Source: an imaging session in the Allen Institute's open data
# When a mouse rests, two groups of inhibitory neurons in visual cortex trade places

This mouse was meant to be learning to lick whenever a pattern of stripes rotated. She worked for eleven minutes and then largely gave up. For the rest of the hour she fidgeted, ran, and ten times stood still for more than ten seconds.

Those rests exposed something that the average activity of her inhibitory neurons hides. The average fell within a second or two of her stopping and then barely changed. Beneath it, one cell in eleven went on sinking, while one in seven, mostly nearer the surface, climbed to about four times its level during running. A rhythm of about 4 Hz grew in the tissue. Through all of this, the inhibitory population kept reporting which stripes were on the screen.

## The circuit and the experiment

Inhibitory neurons are a varied minority in the cortex. From other work, parvalbumin (PV) cells mainly inhibit the cell bodies of excitatory neurons, and somatostatin (SST) cells their dendrites. VIP cells mainly inhibit other inhibitory cells, and neurogliaform cells, common in layer 1, spread a slow, diffuse inhibition. Which of them is active decides where inhibition lands.

In this five-month-old female, inhibitory neurons of all classes carried the calcium indicator jGCaMP8s. A two-photon microscope followed a 400 µm square of primary visual cortex at eight depths, from 26 to 292 µm, about eleven times a second. That covers layers 1 and 2/3, and yielded 503 cells once those seen in two planes were counted only once. Activity is given as ΔF/F, the percentage change in a cell's fluorescence from its baseline. The cells' classes are unknown, so every class name attached to them below is a guess.

The mouse stood head-fixed on a wheel, at an early stage of training. A stationary grating stayed on the screen and turned by 90° at intervals of 7 to 41 s, 359 times in all. A lick within a second of the turn earned water, a premature lick postponed the turn, and a string of misses brought a free drop. There were four gratings, two at each orientation. I call the orientations horizontal and vertical by the usual convention, since the images themselves were not available.

## Long rests redistribute inhibition

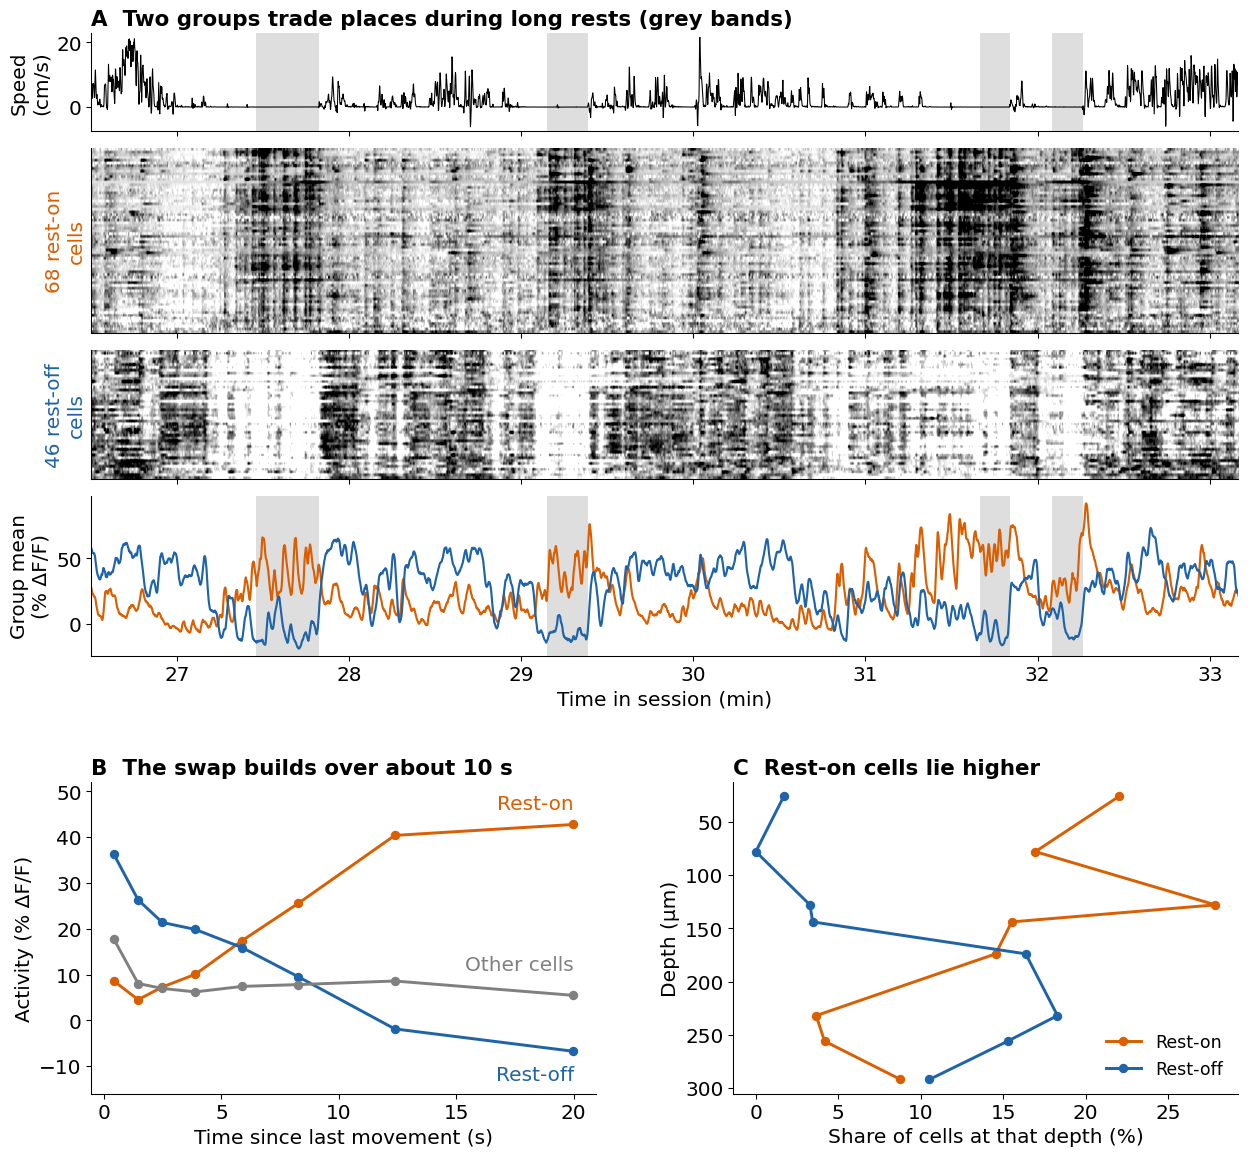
Most cells were more active when the mouse moved, as expected. Running raised the activity of 362 cells (72%) and lowered that of 18. But stillness was not a single state. The circuit in a brief pause, 1 to 5 s after the last movement, differed sharply from the circuit in a long rest, more than 10 s after it.

Sixty-eight "rest-on" cells (14%) rose from 7% ΔF/F in brief pauses to 42% in long rests, against 10% during running. Forty-six "rest-off" cells (9%) fell from 23% above baseline to 5% below it, against 39% during running. The remaining cells averaged 7% in both kinds of stillness. The groups are the two ends of a continuum, and a looser criterion counts about 100 rest-on cells. In the heat maps above, each row is a cell and darker means more active. The swap built up over about ten seconds. When the mouse stirred, the rest-off cells recovered within a second, while the rest-on cells took several seconds to subside.

The two groups lay at different depths. In the three shallowest planes, 22% of cells were rest-on and 2% rest-off. In the three deepest, 5% were rest-on and 15% rest-off.

The long rests supply only 101 s of recording, but the same cells did the same thing each time. Cells picked from any nine rests moved in the predicted direction in the tenth, and the pattern across cells correlated at 0.93 between alternate rests. The swap was not borrowed from the neuropil, the mesh of fibres around the cell bodies. That brightened by about 1.5% around both groups, and all 114 cells kept their direction of change in uncorrected fluorescence. Vertical gratings filled 81% of the resting time and most rest-off cells preferred horizontal ones, but this explained only about a seventh of their fall, and none of the rest-on cells' rise.

The groups also opposed each other weakly while the mouse was moving (correlation −0.22, where chance stayed within ±0.10). One reading is that the rest-off cells inhibit the rest-on cells and release them as arousal falls. SST cells would suit the first role, since they inhibit other interneurons and send axons up to layer 1. A shared input acting on the two groups with opposite signs would explain the data equally well.

## A 4 Hz rhythm comes with the swap

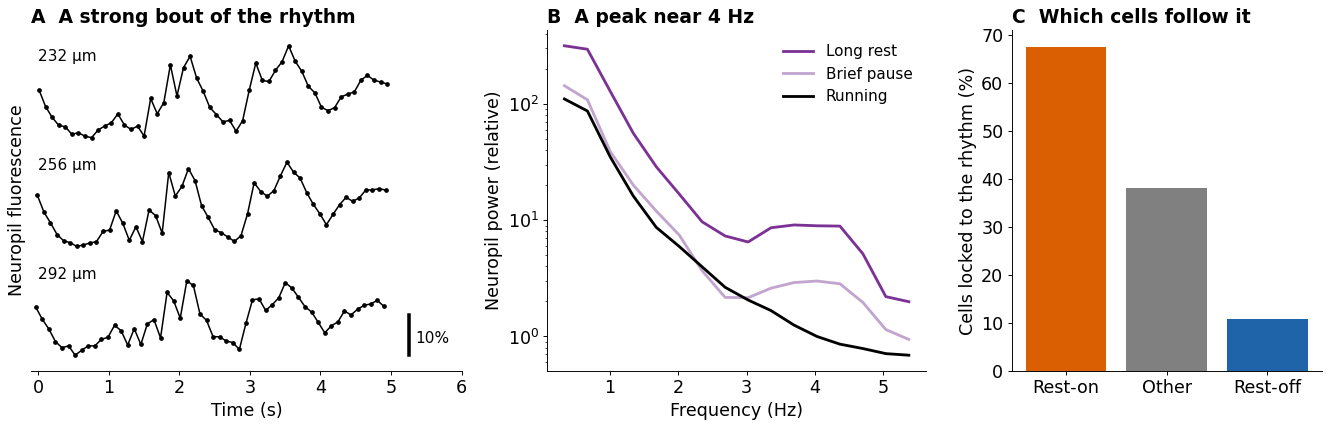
During stillness the neuropil broke into short bouts of oscillation at 3 to 5 Hz. Power in that band was seven times greater in long rests than in running, and three times greater than in brief pauses. It was raised in nine of the ten rests. Slower fluctuations grew too, so the rhythm rode on a generally more synchronous cortex. It was about twice as large in the three deepest planes, but so were the neuropil's other fluctuations, so this does not locate its source.

In long rests, 199 cells (40%) kept time with the rhythm measured in other planes. They included 68% of rest-on cells and only 11% of rest-off cells, although a nearly silent cell has little chance to show a rhythm. Even at equal times since the last movement, a stronger rhythm went with more active rest-on cells (correlation 0.34) and quieter rest-off cells (−0.51).

Breathing could shake the brain at a similar frequency, but shaking should brighten some cells and dim others. Here 198 of the 199 brightened on the same half of the cycle. Subtracting the surrounding neuropil in full still left 38 rest-on cells locked, and almost no rest-off cells.

A 3 to 5 Hz rhythm in mouse visual cortex has been tied to the loop between thalamus and cortex (Nestvogel and McCormick, 2022), and this is probably the same one. Bugeon and colleagues (2022) found that the inhibitory subtypes most active in still, synchronized states are also those most tightly locked to the oscillation of those states, whose frequency they could not measure. These included PV cells, one neurogliaform subtype and a layer 1 VIP type. Many of the shallow rest-on cells could belong to the last two. The same study linked such subtypes to inhibitory receptors for acetylcholine, so a gradual fall in acetylcholine after movement ends is a plausible cause of the slow swap. What this session adds is the timing, and the separation of the two groups in depth.

## The cells hold a stationary pattern for as long as it stays

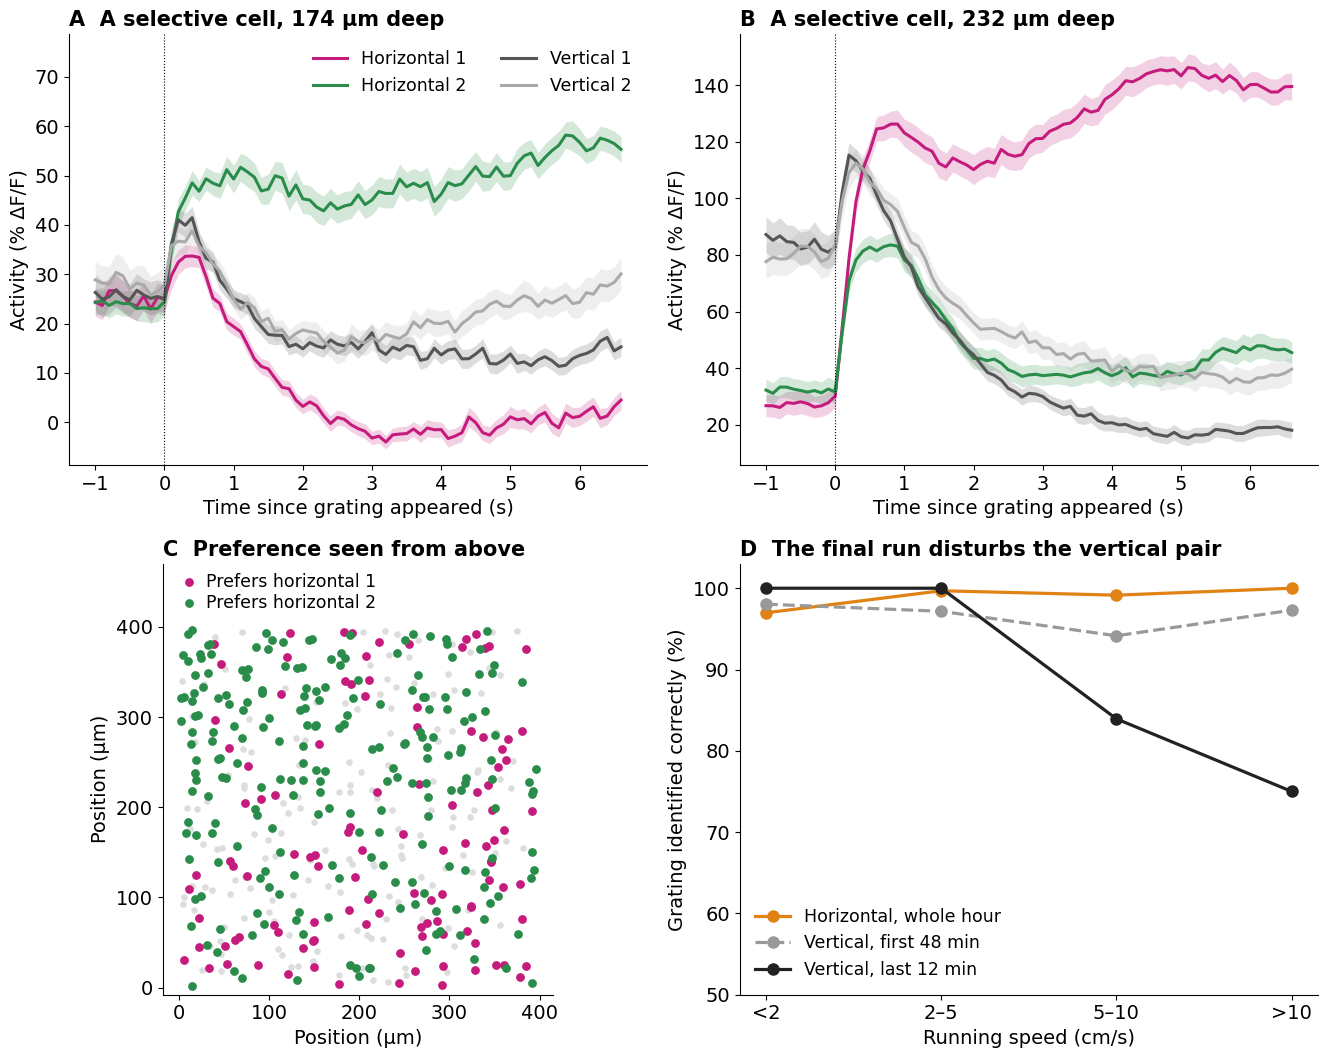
One might expect the response to a motionless picture to fade. Instead, 3.5 to 6.7 s after a grating appeared, 440 cells (87%) still distinguished among the gratings, after allowing for running and slow drift. Of the 289 that distinguished the two orientations, 240 favoured horizontal.

More surprisingly, 327 cells (65%) distinguished the two horizontal gratings from each other, where shuffled labels gave less than one cell on average. The two strongest examples of opposite preference are shown above. These gratings differ by a half turn, which preserves orientation but can move the light and dark bars. The cells were therefore probably reporting where the bars lay. Their preferences were stable between the two halves of the hour (correlation 0.87), and the differences were over five times larger in cell bodies than in the nearby neuropil.

The distinction did not weaken with time. In the median cell, the difference between the two horizontal gratings grew from about 6% ΔF/F at 1 s to 9% at 6.5 s. That growth may be slow accumulation of calcium, since the difference in inferred spiking stayed about level. One second of population activity identified which of the four gratings was showing 96% of the time in held-out parts of the session, whereas the mouse's running alone gave 29%, near the chance level of 25%. Accuracy was 99% for gratings that had stood for 15 to 40 s.

Preferences were intermingled but not random. Among selective cells, the share favouring the second horizontal grating rose from 45% on one side of the field to 82% on the other, about 300 µm away. The gradient ran the same way at all eight depths. A likely mechanism is that each inhibitory cell pools input from a small part of the cortical map of the screen, so a wide bar leaves a faint imprint across the tissue.

This persistent signal also argues against a simple account of the rests, that the mouse shut her eyes. The population identified the grating in all 72 seconds tested during long rests, spanning 13 presentations. Rest-off cells still answered the eight unrewarded changes that fell in those rests, by 9% ΔF/F on average, as at other times. Their steady activity had gone, but vision could still drive them.

## One long run disturbed the signal for vertical bars only

The two vertical gratings were distinguished by fewer cells, 142 (28%), and their signature was less stable. When the mouse was nearly still, the population identified horizontal and vertical gratings equally well, at about 98%. She then spent most of the last twelve minutes running. Above 10 cm/s in that stretch, horizontal gratings were still identified every time, but accuracy for vertical gratings fell to 75%. Every error confused one vertical grating with the other.

Speed alone does not explain this. In earlier, shorter bouts above 10 cm/s, which supply only 37 s, accuracy for vertical gratings was 97%. Nor does the passage of time, since accuracy returned to 100% when the mouse slowed near the end. About 60% of the errors at speed fell within two minutes, when six vertical gratings in a row were each mistaken for the other member of the pair. The information was not destroyed: a readout based on running periods alone recovered 93%. The pattern seems mainly to have shifted, and for a while to have reversed.

Eye position would account for this. Head-fixed mice move their eyes almost entirely sideways (Zahler and colleagues, 2021). A sideways shift of gaze slides along horizontal bars and changes nothing, but it carries vertical bars onto different parts of the retina. A shift of one bar's width would exchange light and dark. No eye record was available, so this remains a guess.

## A change excites deep cells and suppresses many shallow ones

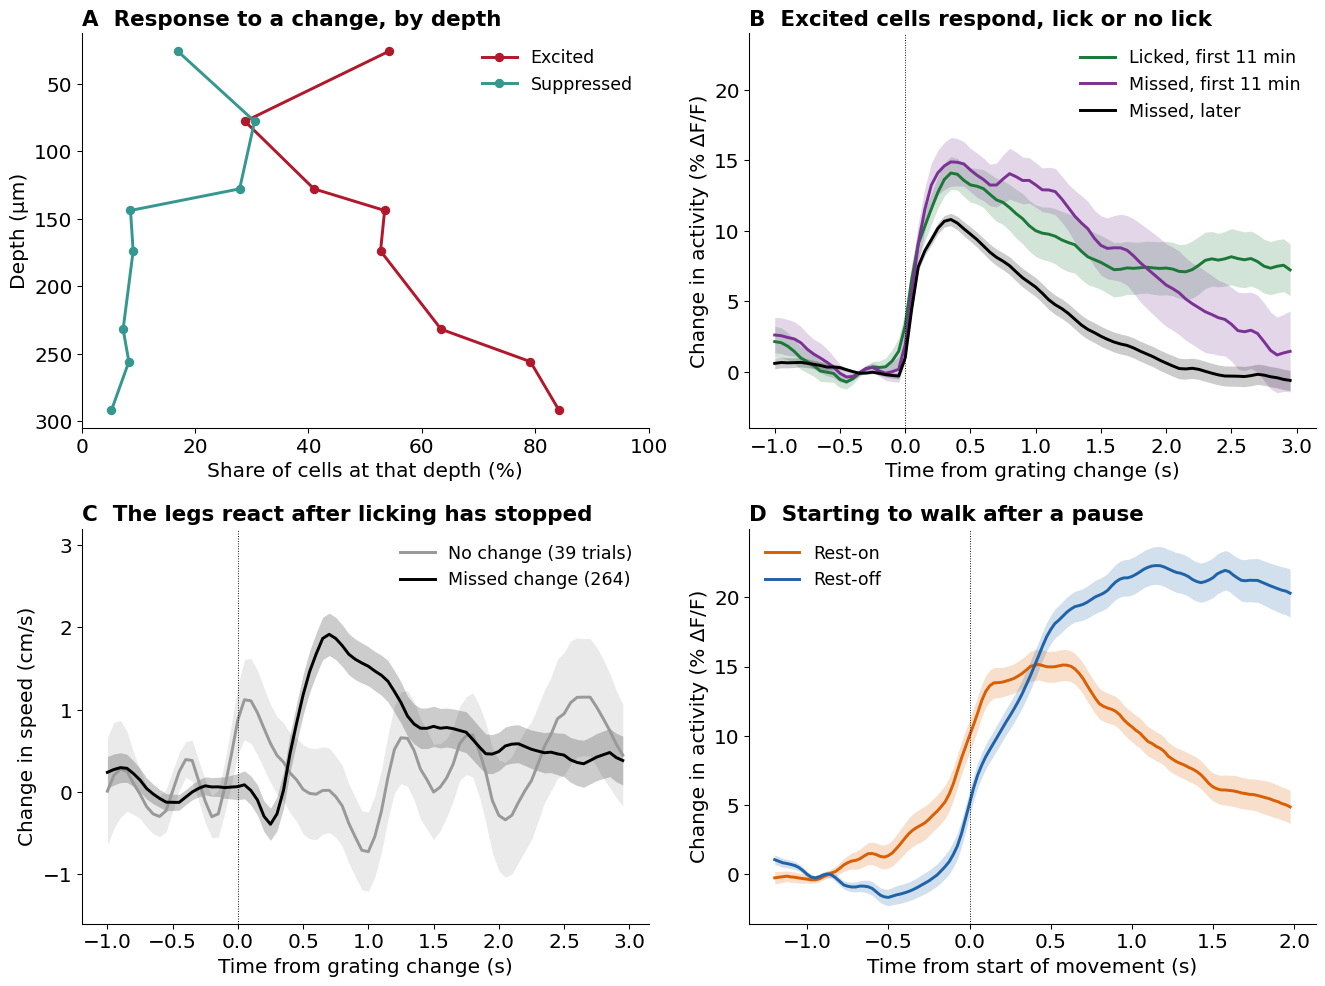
A turn of the grating excited 291 cells (58%), counting only changes that the mouse let pass. Their response began within about 50 ms, peaked at 11% ΔF/F after 0.35 s, and had halved by about 1.2 s. The excited share rose from 29% at 78 µm to 84% at 292 µm, as expected if the drive arrives from layer 4 below. The topmost plane broke the trend, with 54%.

Seventy cells (14%) were suppressed, reaching a trough of 7% ΔF/F at 0.6 s. They made up about 30% of cells at 78 and 128 µm, and under 10% at every greater depth. Sixty dipped whichever way the grating turned, so most were not simply losing a preferred stimulus. The count depends on subtracting the brightening neuropil: uncorrected fluorescence fell in 54 of them around the trough, but in only 28 over the first 0.8 s. On 34 changes with no wheel movement both effects persisted, although the excitation was less than half its usual size.

Only two of the suppressed cells were rest-on cells. The upper cortex therefore holds at least two nearly separate groups, one checked by visual change and one recruited by rest. The later timing of the suppression would fit inhibition from the excited cells, although calcium signals also fall more slowly than they rise. VIP cells are known to be suppressed by high-contrast gratings (Millman and colleagues, 2020) and Sncg cells, another inhibitory class, by gratings in general (Bugeon and colleagues, 2022), which makes both candidates.

One event supports this reading. When the task ended, with the mouse still running at about the same speed, mean activity jumped from 28% to 50% ΔF/F. The cells most suppressed by changes tended to rise most (correlation 0.48), as though the grating had been holding them down. Against it, the suppressed cells were not especially active in the 20 s before the first grating. What the screen showed in those two periods is not documented. Rest-on cells also rose when the task ended, from 10% to 43%, so they can reach their resting level in a running mouse.

## The licking stopped, but the detection did not

In the first eleven minutes the mouse licked for 32 of 50 changes. She also licked prematurely on nearly half of all trials, and on three of five trials with no change, but guessing at her overall rate would have caught only about 20% of the changes. Afterwards she licked for 6 of 277. She went on collecting free drops, ever more slowly, and let the last seven pass.

The excited cells did not predict her choices. In the first quarter second, their response averaged 10.0% ΔF/F on early hits and 10.7% on early misses. On the 271 later misses it was 8.0%, a modest drop that could reflect disengagement or a higher starting level of activity.

Her legs show that the change still reached the motor system, though not necessarily through this cortex. After late changes with no licking at all, she sped up by an average of 1.6 cm/s, beginning about 0.4 s after the turn. Randomly chosen moments stayed within ±0.4 cm/s, and trials without a change gave no such increase. If she was standing, she moved within 1.25 s on 67% of 79 changes, compared with 24% of comparable moments without one. Many of her misses were therefore not failures to see. Fading thirst, or a still weak link between the change and the water, is a better explanation than any failure in this circuit.

## Movement recruits nearly every cell, with little advance warning

When the mouse set off unprompted after a pause, as she did 91 times, 463 cells (92%) became more active. The population peak of 19% ΔF/F was three times the population's response to a grating change. Even rest-on cells joined in briefly, rising at nearly the same moment as most other cells. The rest-off cells were late. They reached half their peak 0.3 s after the rest-on cells (95% interval 0.23 to 0.38 s), then stayed high while the rest-on cells declined. A fast, shared input followed by inhibition from the rest-off cells would produce this sequence, although differences in calcium handling could also contribute. Either way, rest-on cells are not simply switched off by movement.

The population began to rise about 0.2 s before walking, and about 0.6 s before 56 unprompted bouts of licking. This looks like preparation, but the evidence is weak. In the 55 starts with no preliminary twitch of the wheel, the lead shrank to about 0.1 s, close to the time between images. Nearly every unprompted lick was preceded by wheel movement. The cells may be reporting the first small adjustments of posture.

Only 18 cells (4%) neither responded to changes nor distinguished the gratings, and 14 of those lay within 150 µm of the surface. They were not idle. Seventeen responded when the mouse began to move, like most of their neighbours, and ten were rest-on cells. Even the cells that ignored the screen were following the animal's state.

## What this hour suggests

In this one mouse, inhibition in upper visual cortex carried two things at once: a precise, lasting record of the pattern on the screen, and a signal of the animal's state that shifted as stillness went on. The second changed which inhibitory cells were active without erasing the first. All the long rests came after she had stopped working, so the session cannot say whether the swap belongs to disengagement, to drowsiness or to any long stillness. The most direct next test is molecular: whether the rest-on and rest-off cells belong to distinct classes, and whether one inhibits the other.

